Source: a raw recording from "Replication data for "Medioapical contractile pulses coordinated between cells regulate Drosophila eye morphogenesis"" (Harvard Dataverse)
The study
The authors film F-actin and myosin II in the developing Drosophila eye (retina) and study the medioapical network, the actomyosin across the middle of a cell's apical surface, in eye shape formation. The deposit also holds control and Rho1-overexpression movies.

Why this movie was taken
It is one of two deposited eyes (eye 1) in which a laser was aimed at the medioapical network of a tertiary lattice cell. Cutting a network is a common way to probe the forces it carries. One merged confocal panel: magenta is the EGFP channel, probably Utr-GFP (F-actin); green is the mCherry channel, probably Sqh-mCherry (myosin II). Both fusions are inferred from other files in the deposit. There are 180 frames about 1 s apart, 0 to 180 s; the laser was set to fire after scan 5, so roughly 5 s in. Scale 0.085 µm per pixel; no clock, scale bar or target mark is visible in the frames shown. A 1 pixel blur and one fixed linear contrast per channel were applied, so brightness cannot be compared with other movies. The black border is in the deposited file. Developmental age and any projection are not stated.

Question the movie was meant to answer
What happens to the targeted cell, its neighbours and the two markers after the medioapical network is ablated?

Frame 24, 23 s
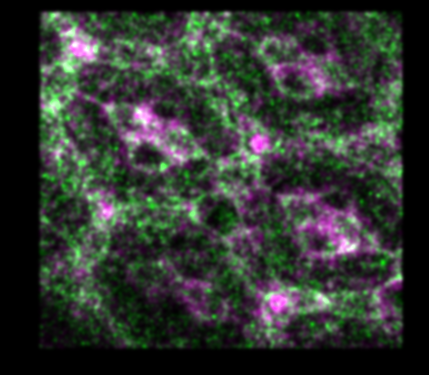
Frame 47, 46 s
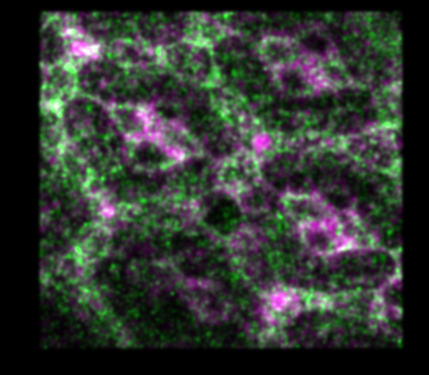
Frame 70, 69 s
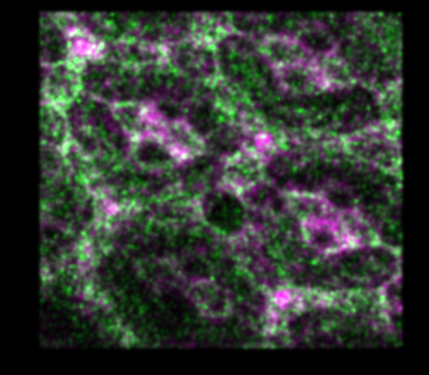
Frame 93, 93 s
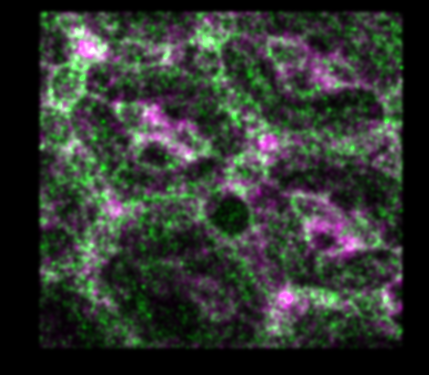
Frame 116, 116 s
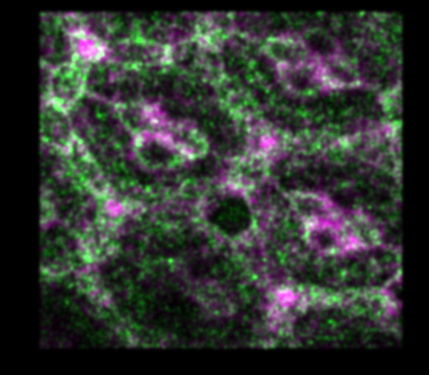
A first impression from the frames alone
One neighbour shrinks and F-actin collects at a single border, without a closing ring. Seen: this lattice cell is a clear rounded ring at about 40 to 61 s and becomes a small, wedge-like patch by 93 to 139 s, while F-actin concentrates where it meets the targeted cell. Other parts of the rim do not gain similarly. Inference: the neighbour may contract unopposed when its partner loses contractility, a cell-to-cell tug of war, and the anchored bristle group behind it would make this side special. Passive compression by a swelling target remains possible.

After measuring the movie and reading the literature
A neighbour shrinks as the cut cell widens
In both films of a laser-cut cell in the developing fly eye, the cut cell's dark area widened while the cell between it and the nearest bristle shrank by about a quarter to a half in three minutes, but two cuts cannot show whether that neighbour pulled or was squeezed, and the F-actin gain at their border was modest.

Tests that the interpretation needs and that could not be run come first: repeated cuts, a mock laser hit, outlines of the target's other neighbours, and labelling that assigns border F-actin to one cell. Cause is therefore untested. A test that I could run, comparison with other cell edges, came out partly against the F-actin claim.

Lattice cells of the fly retina carry a contractile mesh across their apex. A laser was aimed at that mesh in one cell, which then darkens and widens. The first reader saw one neighbour shrink and F-actin gather at a single border.

The shrinkage is seen in 2 of 2 cuts. In the main movie the bristle-side neighbour ends at 0.75 (0.67-0.76) of its area, while 3 of 3 usable non-adjacent cells end level. It is gradual, and no wedge appears. In eye 2 the neighbour falls to about half while 2 of 2 reference cells lose 11-15%; backward tracking fails there. Against a special effect, 3 of 3 usable traces from the uncut control also dip to 0.70-0.79 in 174 s. The main movie alone is within normal pulsing; only eye 2 exceeds it.

The border F-actin does rise, about 1.26-fold and 1.28-fold, while border-sector myosin rises by only 1.11-fold and 1.03-fold. But 2 of 18 reference sectors in the main movie also rise by 1.2-fold or more, one by 1.55. The contact shortens, so length times F-actin changes only 1.17-fold and 0.79-fold. Other parts of the target's rim gain too, and in eye 2 the left and lower rim fills. The single-border part is not upheld.

A tug of war is not shown. The neighbour's medial myosin concentration does not rise clearly. Area sums match in the main movie, as squeezing predicts, but not in eye 2. The order of events differs between eyes and lies within the averaging window. Sideways narrowing favours some contraction of its own. The hole widens on other sides too.

Data handling: frames were averaged over about 9 s, which hides fast order but cannot make a three-minute trend. The deposited panel may be a projection; tilt or focus loss could mimic area change, and only the level reference cells speak against that. Outlines follow fluorescent rings, not membrane.

The nearest paper that I opened, PMC6424563, reports expansion of the cut cell and strain in surrounding tissue after medial-apical ablation in Xenopus. The source paper was not readable; its title already announces pulses coordinated between cells. What remains is the area course of one lattice neighbour in two cuts: a further case of a known kind.

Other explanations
1. Passive compression. For: matching sums in the main movie; the hole expands on other sides too (up to 0.86 and 1.17 um), so the bristle side is not shown to be special. Against: cross-axis narrowing; sums do not match in eye 2. About 30%.

2. Ordinary contraction pulse that coincides with the cut. For: 3 of 3 usable control traces reach 0.70-0.79. Against: both cuts go the same way, eye 2 exceeds the control swings, little or no recovery within 3 min. About 25%.

3. F-actin part: concentration by a shortening border, ordinary local fluctuation, or incomplete wound-edge assembly. For: the contact shortens (2.36 to 2.18 um; 1.17 to 0.72 um), and length times F-actin changes only 1.17-fold and 0.79-fold; 2 of 18 and 1 of 12 reference sectors rise 1.2-fold or more; eye 2 fills other rim parts. Against: in eye 2 the border rise (1.28) exceeds all 12 reference sectors (maximum 1.24), and in the main movie length alone does not account for it. Together about 80% for the F-actin part.

4. Tracking, focus or projection artefact, about 10%: main-movie tracking is robust; tilt or focus change is untestable without z data.

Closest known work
Nearest paper opened: PMC6424563 (excerpts). Same: medial-apical laser ablation, expansion of the cut cell, strain measured in surrounding tissue. Differs: Xenopus, no lattice cells, no single-neighbour area trace or border F-actin in the excerpts read.

PMC3994776 (opened, excerpts): Drosophila embryo wounds with actomyosin cable and pulsed junction shrinkage in neighbours. Same kind of neighbour and wound-edge response; larger wounds, 90 min.

PMC5443664 (opened, excerpts): fly eye cone cells, contact ablation and myosin-dependent tension; no medioapical cut.

PMC4683098 (opening of abstract only): local optogenetic change of contractility in the fly embryo.

PMC10737437, PMC8908789, PMC5856465 (refused): same laboratory; leads only.

Left as new: in 2 cuts, the area course of one lattice neighbour. The F-actin part is not established as distinct.

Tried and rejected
First tracker failed on a black-border seed and on the eye 2 neighbour, replaced. Backward tracking of the eye 2 neighbour fails on early frames, giving the opposite trend (1.0 to 3.9 um2) because it locks onto a smaller contour; discarded after inspecting forward overlays, so -50% is insecure. Six of 9 control contours jumped or collapsed and were dropped by eye; the control range is rough, F-actin only, 6 s frames. Lead/lag unresolved. Reference-sector test run at review weakened the F-actin claim. The target's other neighbours (secondary and primary cells) were not segmented, so 'one neighbour' is untested. Rho1 movies not opened: no ablation, no myosin channel.

